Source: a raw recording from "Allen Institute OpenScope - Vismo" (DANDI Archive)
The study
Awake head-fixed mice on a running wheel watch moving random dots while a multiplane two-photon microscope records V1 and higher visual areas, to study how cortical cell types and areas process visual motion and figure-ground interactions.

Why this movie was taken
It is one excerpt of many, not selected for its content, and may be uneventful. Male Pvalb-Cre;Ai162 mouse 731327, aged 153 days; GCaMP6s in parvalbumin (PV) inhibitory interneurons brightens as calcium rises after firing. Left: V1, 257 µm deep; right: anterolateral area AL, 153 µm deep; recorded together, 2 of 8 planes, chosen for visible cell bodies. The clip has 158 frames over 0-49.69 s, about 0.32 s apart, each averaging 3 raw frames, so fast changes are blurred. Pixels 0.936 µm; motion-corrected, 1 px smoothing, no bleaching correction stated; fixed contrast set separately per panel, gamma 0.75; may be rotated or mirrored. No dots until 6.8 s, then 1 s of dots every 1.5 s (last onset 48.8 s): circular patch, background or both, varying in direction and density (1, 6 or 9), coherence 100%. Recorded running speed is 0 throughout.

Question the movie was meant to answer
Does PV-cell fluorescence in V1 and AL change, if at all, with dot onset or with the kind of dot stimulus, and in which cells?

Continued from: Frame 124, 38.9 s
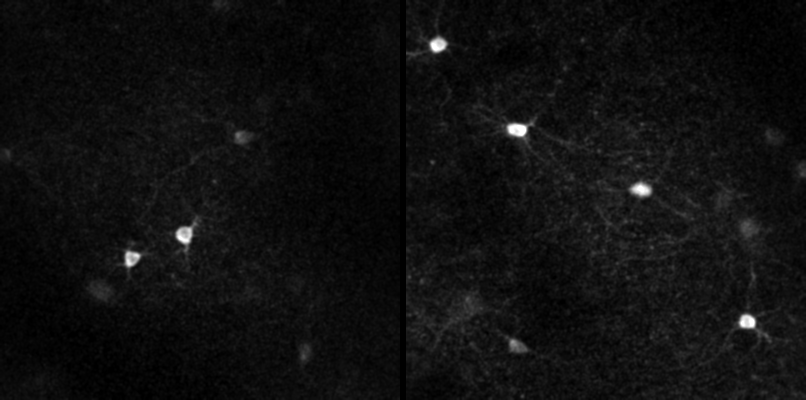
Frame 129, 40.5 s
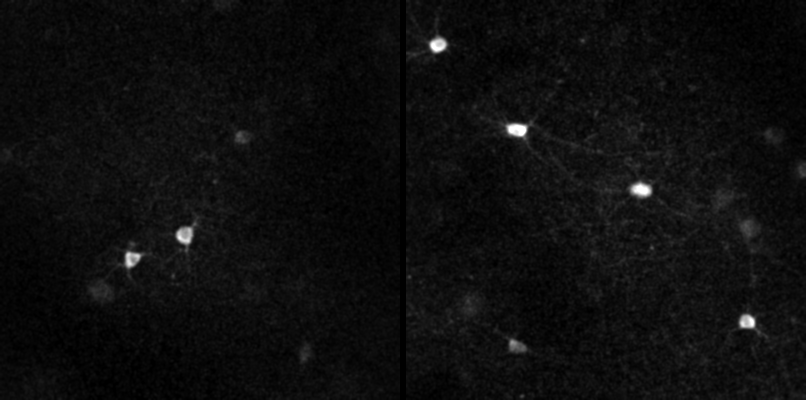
The AL PV cells reach their peak and start to clear the calcium they gained at 38.9 s. The uppermost and lower-right somata are brightest at 39.2 s and the central and upper-left at 39.6 s, as expected for a slow sensor lagging a burst of firing. The neuropil mesh and dendrites then fade by about a quarter by 40.5 s. The lower-right cell is the clearest case: its main lower branch dims gradually but stays traceable in the same place, and its soma loses about a fifth. The central soma stays bright, perhaps too close to display saturation to show its decline.

Dense background dots return at 39.8 s, yet AL shows no second rise by 40.5 s beyond a few per cent in the central and uppermost somata. The background now moves in a different direction, so this agrees with a preference in AL but could equally mean that the burst was spontaneous.

V1 keeps declining until 39.9 s, the main cell by about a sixth and the smaller faint soma by about a quarter from 38.9 s, and then its neuropil lifts by nearly a fifth with the new dots. The somata recover only slightly, so any V1 response here is small.

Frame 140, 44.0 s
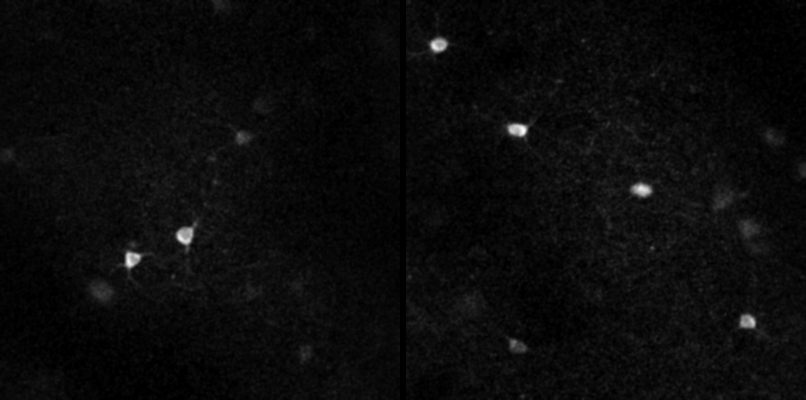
AL's PV cells continue to lose calcium, with a shared rebound in both areas on the way. After sparse background dots appear at 41.3 s, the neuropil rises by about a quarter in AL and V1 by 42.1 s; the main V1 cell gains about a fifth by 41.8 s, the angular cell about a sixth and the smaller faint soma about half by 42.1 s, and AL's uppermost, upper-left and central somata regain 5-10%. That timing suits a modest visual response riding on a falling baseline. The dense background dots at 42.8 s lift V1 neuropil by about a fifth but give little in the somata, so density alone does not set the response.

By 44.0 s the central and upper-left AL somata have lost over a quarter since 42.4 s and the lower-right about 30%, coming below display saturation, and the dendrites between the first two fade. Decline over several seconds suits GCaMP6s after the strong AL rise, perhaps prolonged by continued firing.

Depth contributes at the end: as these branches vanish, the dim AL cell regains its side process, and V1's main cell shows thin branches below it as its nucleus fills in.

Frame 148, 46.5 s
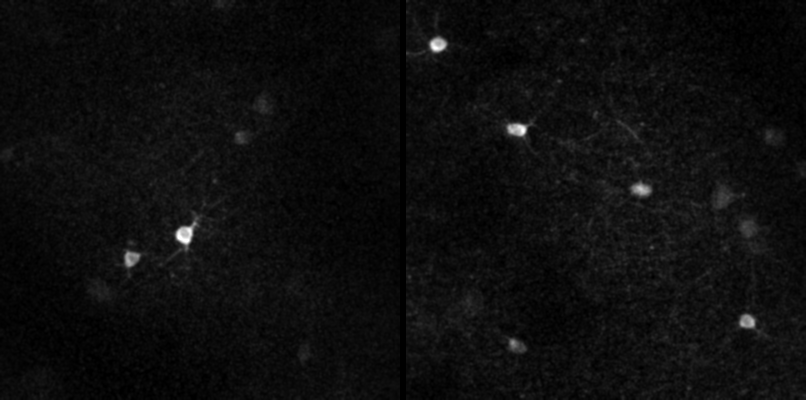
The main V1 PV cell raises its firing, probably in response to the dots at 45.8 s. Its soma changes little from 44.6 to 45.6 s, is not yet clearly brighter at 45.9 s, and then gains about half by 46.5 s as its upper process and several thin dendrites light up. A start after onset and a climb over 0.3-0.7 s suit visual drive through slow GCaMP6s, and soma and dendrites brighten together. V1 neuropil rises by about a quarter.

AL takes part more weakly: its neuropil gains about a third from 45.6 s, and the uppermost, upper-left and lower-left somata brighten by roughly 10-25%, while the central soma stays flat. The sparse background dots at 44.3 s produced only small gains, about a tenth in the main cell, so the patch-and-background pattern may be more effective, though one trial of each cannot show it.

The angular neighbour moves the other way, losing about a fifth from 45.3 to 46.2 s with its nucleus exposed, and at 45.9 s the larger faint V1 soma and AL's dim cell step up in brightness as the curved AL neurite returns. The tissue is therefore moving back through focus, which could add to the main cell's rise.

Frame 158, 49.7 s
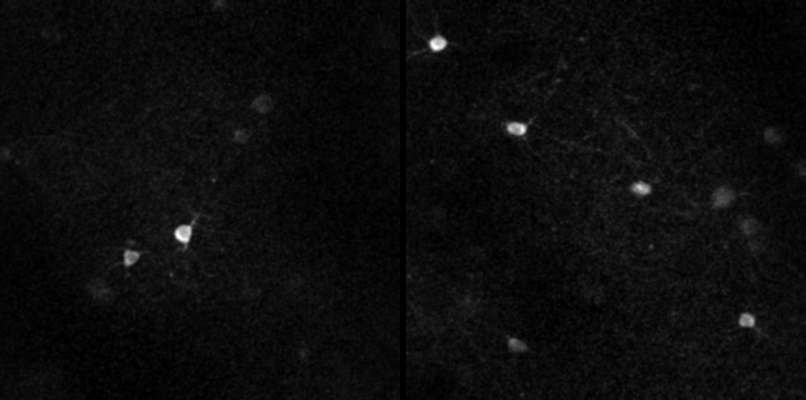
PV cells in both areas gain calcium with background dots at 47.3 s and lose it after the dots end. From 47.2 s the V1 neuropil rises by more than 40% by 47.8 s and AL's by about a quarter at 47.5 s. The main V1 soma gains about 15% with its branches visible, and in AL the lower-right soma gains about 40%, the central and upper-left somata about a fifth and the uppermost about a tenth by 48.1 s, with dendrites from the upper-left neighbour standing out. By 48.7-49.1 s the neurites fade and most somata return to or below their earlier level, as expected for a brief drive read by GCaMP6s.

The final dots at 48.8 s bring nothing comparable by 49.7 s; the main cell stays slightly below half-second-earlier levels and AL's somata are low, so even dense patterns can fail. V1's larger faint soma and AL's dim cell remain partly restored, so the tissue has come part of the way back toward its starting depth.

Across the clip, background motion is more often followed by shared rises than a lone patch, but the size varies from trial to trial and spontaneous activity of similar size occurs without dots.

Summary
PV interneurons are sparse inhibitory cells that pool local and long-range input and release GABA onto pyramidal cells, mostly near the soma. GCaMP6s reports their firing as slow calcium rises. Before any dots, somata and neuropil of both areas already rose and fell together (a shared jump at 3.2 s, a decline by 6.3 s), so internal drive alone can move this signal.

Once dots begin, fluorescence in both areas fluctuates at the 1.5 s rhythm of the stimulus. Most rises include somata as well as neurites: 7.0-9.2 s in both areas, 17.3-21 s in repeated cycles, 32.3 and 35.3 s mainly in V1, 29.4 and 38.9 s mainly in AL, and 46.2-48.1 s in both. Single trials vary, and some onsets pass without a rise.

Slow movement through focus ran beneath all this. V1's larger faint soma and AL's dim cell faded from 7 s, remained weak at 35.8 s and partly returned from 45.9 s. The mouse was not running, so locomotion does not explain the changes.

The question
PV fluorescence does change with dot onset in both areas, modestly and unreliably. Averaged over onsets, the neuropil is highest within about 0.9 s of onset and lowest just before the next. After local background is subtracted, the same rhythm remains in the main, angular, smaller faint and soft V1 cells and in AL's central, upper-left, uppermost and lower-right cells; it is not detectable in AL's lower-left cell. Typical somatic changes are only about 5%, so no cell answers every onset. Part of the diffuse signal also follows the dots in the darkest tissue, so stray screen light or out-of-focus fluorescence may inflate the neuropil figures.

The kind of dots seems to matter. Dots that included the background were followed by neuropil rises averaging about 11% in V1 and 14% in AL, whereas the five lone patches were followed by falls of about 6% and 15%; AL somata showed the same contrast, V1 somata less certainly. Another density clip from this mouse agrees; a clip varying dot speed agrees only for AL somata. Dense dots drove V1 neuropil better than sparse ones here, but three of the five patches were sparse, and the density effect was weaker in the other clip, so it is not settled.

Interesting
1. AL rose more than V1 when the background moved in the 90-degree direction, clearly at 23.3, 29.3 and 38.3 s but not at 45.8 s. AL may prefer that direction, or receive input from a different part of the visual field; in other work AL is activated more strongly than V1 by coherent dots [PMC7366664]. Confidence is moderate: neuropil in the other density clip agrees, but the speed clip does not. Many shuffled repeats of each direction would test it.

2. Lone patches were followed by falling rather than rising signals, although V1 PV cells elsewhere prefer small centred gratings [PMC5946730]. The patch may have missed these cells' receptive fields. Confidence is low with five trials; mapping receptive fields and moving the patch onto them would decide.

3. The two neighbouring V1 PV cells sometimes diverge, near 33.5 s and again at 46.5 s, perhaps through different inputs despite the electrical coupling known between many PV cells. Depth explains part of the angular cell's course, but it also dims by half near 25 s while the larger faint soma stays steadily faint, which favours activity. A calcium-insensitive red label would separate the two.

